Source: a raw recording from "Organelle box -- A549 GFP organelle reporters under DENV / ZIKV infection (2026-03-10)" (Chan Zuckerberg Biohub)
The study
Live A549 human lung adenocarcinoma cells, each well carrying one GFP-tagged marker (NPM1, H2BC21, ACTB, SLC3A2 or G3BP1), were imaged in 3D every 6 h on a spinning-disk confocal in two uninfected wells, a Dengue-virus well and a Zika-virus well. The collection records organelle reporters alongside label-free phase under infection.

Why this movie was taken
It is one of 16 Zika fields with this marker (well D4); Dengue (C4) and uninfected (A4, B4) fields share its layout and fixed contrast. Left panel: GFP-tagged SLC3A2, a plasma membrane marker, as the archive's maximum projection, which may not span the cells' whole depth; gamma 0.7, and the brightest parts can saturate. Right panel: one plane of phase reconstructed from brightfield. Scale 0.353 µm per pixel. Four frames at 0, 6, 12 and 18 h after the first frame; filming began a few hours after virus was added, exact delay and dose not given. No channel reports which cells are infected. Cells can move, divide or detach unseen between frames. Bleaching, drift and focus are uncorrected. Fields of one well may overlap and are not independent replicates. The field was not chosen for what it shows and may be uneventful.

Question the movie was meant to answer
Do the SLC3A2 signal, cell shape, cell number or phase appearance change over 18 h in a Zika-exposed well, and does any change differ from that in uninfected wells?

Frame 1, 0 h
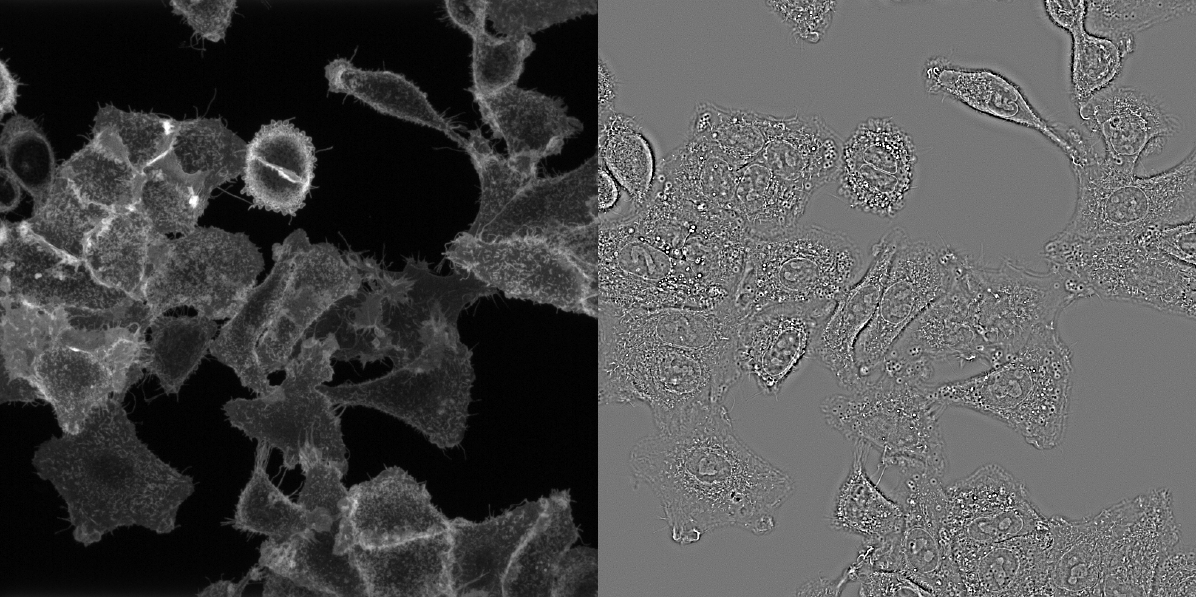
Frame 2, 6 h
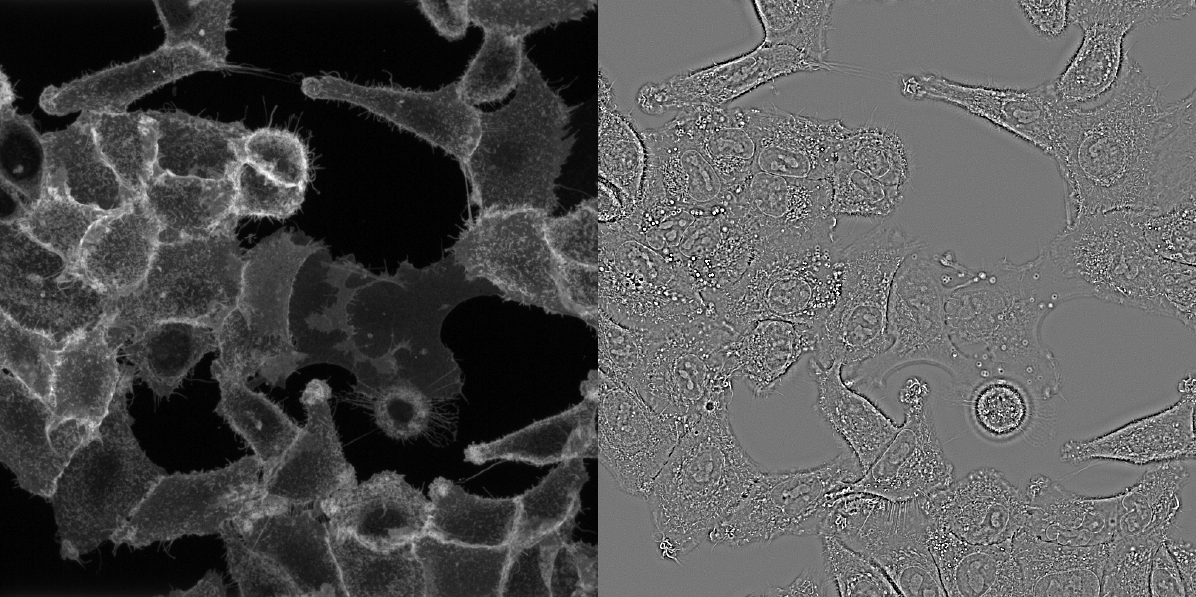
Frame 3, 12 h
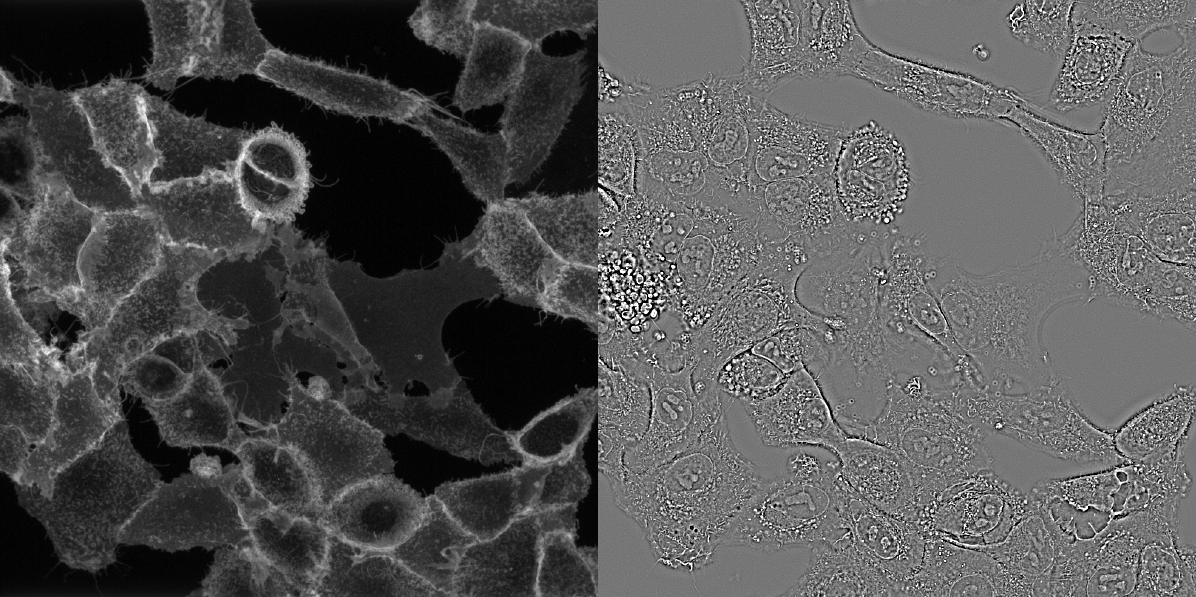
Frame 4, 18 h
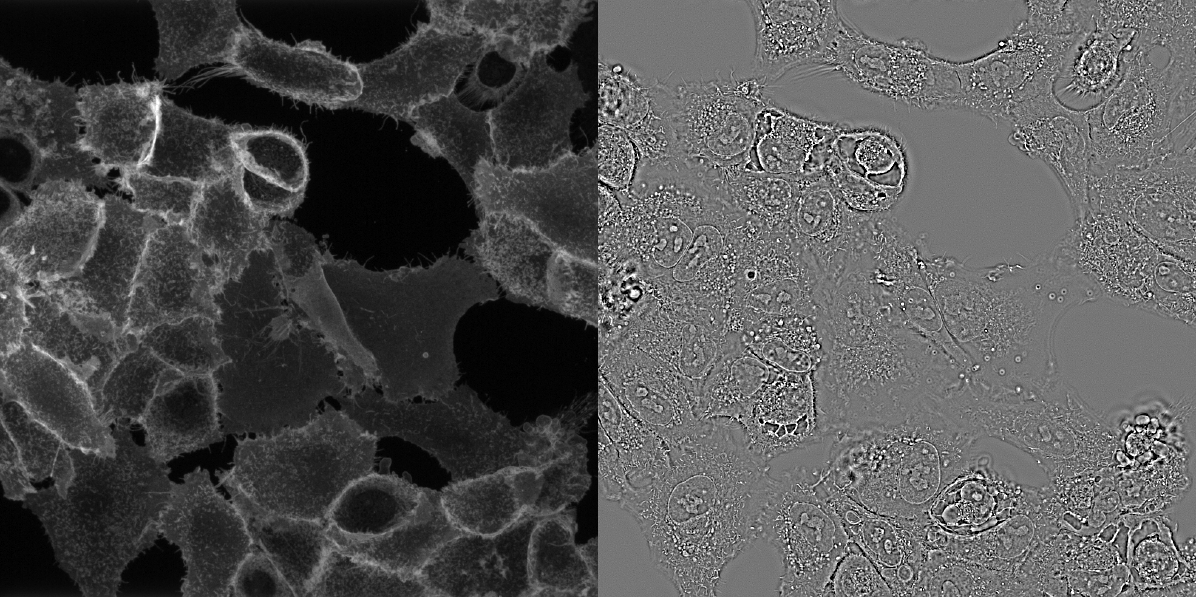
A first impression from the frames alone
Clear phase pockets lie under apparently continuous SLC3A2 surface and lack an SLC3A2 rim. Seen: at 18 h phase shows sharply bounded clear pockets in the cell beside the doublet, yet in the close-up that cell keeps a continuous, finely speckled SLC3A2 surface, with no matching holes or rings. The pocketed half of the doublet also shows no rim around its granular body. Inference: fluid trapped between cells, or fresh plasma-membrane-derived vacuoles, should carry marker-positive borders. Missing rims therefore lean toward swollen internal compartments such as ER or late endolysosomes. This narrows the origin the notes left open. Known: Zika can cause ER-derived vacuoles in some cells. The projection and surface speckle could hide faint rims, and infection is unmarked.

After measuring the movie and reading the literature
Clear pockets inside Zika-well cells lack surface-marker rims
Late in a Zika-exposed well, some lung cells fill with clear pockets whose inner walls show no detectable surface-membrane marker, unlike real gaps between cells, which fits the already known swelling of compartments inside Zika-infected cells.

Tests that cannot be run here come first: nothing marks infection, ER, lysosomes or outside fluid, and the z-stack is not available. Cause and organelle are therefore untested.

What is seen: by 18 h a dim cell at the top of the island and one half of the neighbouring doublet, normal at 0-12 h, hold clear, sharply walled pockets in phase; others lie at lower left at 18 h and lower right at 12 h. The reader's observation holds for their inner walls. I traced walls on phase alone and then read SLC3A2. Ten of 10 inner-wall traces that follow their line, from 8 pocket groups in three Zika fields, show no SLC3A2 ridge (0.35-1.13 of the flanks). Known membranes traced the same way give 1.75-4.10 in 6 of 8; the other two traces ran onto the wrong line. Three more pocket traces drifted off and are not counted. One outer border, at 12 h, is positive because it lies on a cell contact (2.66). Two inner walls have partial signal. An earlier box test failed on known contacts and is not relied on.

The doublet is clearest: its cortex is bright, ten times the interior, but the granular body facing the pocket has no rim. Trapped fluid is also testable. Three open gaps between cells, in Dengue and uninfected fields, are clear in phase but black in GFP with marked edges. The dim-cell and lower-left pockets instead stay covered by marked surface. Fluid under or over a cell is less well excluded.

Could processing produce this? A maximum projection that may not span the cell can hide faint rims under surface speckle or miss walls outside its depth. Rims like a cell's free edge should show in most walls; rims at a quarter of the sheet could be missed in several. Reconstruction alone is unlikely, since neighbours look normal.

Large pockets were seen by eye in 3 of 3 Zika fields, 0 of 2 uninfected and 0 of 1 Dengue, where two cells carry many small vacuoles. This is one Zika well, unblinded, with possibly overlapping fields, and automatic counts did not separate conditions.

The reader's step to ER or late endolysosome is partly earned. The data weigh against open gaps and fresh surface-derived vacuoles but do not name the organelle; SLC3A2 can itself reach lysosomes. A shrunken dying cytoplasm remains possible, especially in the doublet. ER is favoured from literature: PMC7697661, the nearest paper opened, describes Zika vacuoles and cites ER origin (also). The original report could not be opened. Left as new is only the live surface-marker test in A549; the record has no paper.

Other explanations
1. Swollen late endolysosomes or macropinosomes with diluted marker: weak rims would be missed, and the Dengue field shows another vacuole form. Against: SLC3A2/4F2hc can be recruited to lysosomes (PMC4455107 abstract), so missing rims do not favour lysosomes. About 0.2.
2. Fluid trapped between cells or a cell within a cell. For: one border of the 12 h group is a marked contact (2.66). Against: inner walls unmarked, and open gaps between cells are GFP-black with marked edges. Fluid under or over a cell, covered by its marked sheet, is less well excluded. About 0.08.
3. Cytoplasm shrunken from the cortex in a dying cell. For: the doublet looks like this and blebbing cells are nearby. Against: branched, septate pockets in flat cells. About 0.15, more for the doublet.
4. Focus or phase-reconstruction artefact. For: focus uncorrected. Against: sharp normal neighbours in the same frame, repeats in other fields. Below 0.03.
5. Real rims hidden by projection or speckle. Rims like the free edge would be seen in most walls; rims at a quarter of the sheet would be missed in several (injection z 0.6-0.9 in the weakest). Not excluded for faint rims.

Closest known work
Nearest opened: PMC7697661 (passages read). Same: massive vacuoles in Zika-infected cells, citing ER origin in fibroblasts, astrocytes and HeLa. Differs: neural progenitors, fixed electron microscopy, no SLC3A2.
PMC6971992 (review, passages read): ER-derived Zika vacuoles, blocked by a PI3K/Akt inhibitor. Differs: no surface marker.
PMC7508361 (passages read): paraptosis-like vacuoles and dilated ER in Zika-infected myoblasts.
PMC9555206 (passages read): heparin reduces Zika vacuoles in neural progenitors.
PMC13288479 (searched inside): Zika in A549, no match for vacuole or paraptosis.
Monel et al. 2017 EMBO J (PMC5470047): could not be opened; known second-hand as the original report.
PMC4455107 (abstract only): SLC3A2/4F2hc recruited to lysosomes.
Left as new: only the live SLC3A2 rim test in A549.

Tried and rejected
The automatic pocket detector missed obvious pockets, so its zeros mean nothing. The phase-ridge length measure was not specific: 304 (main) and 362 (ZIKV_15) at 18 h, but 168 in ZIKV_9 and 204-292 in an uninfected field. The box rim test had no ridge in the two blebs and one contact, and did not detect a septum or two contacts (z 0.2, -0.2, -0.9), because its boxes caught granules; its negative pocket scores (z -1.0 to 1.6 for 18 h pockets) therefore do not stand alone, though injected rims were recovered. Traced walls replaced it. The Dengue small-vacuole cells scored z 1.1 and 1.6 in that same weak test, no conclusion.

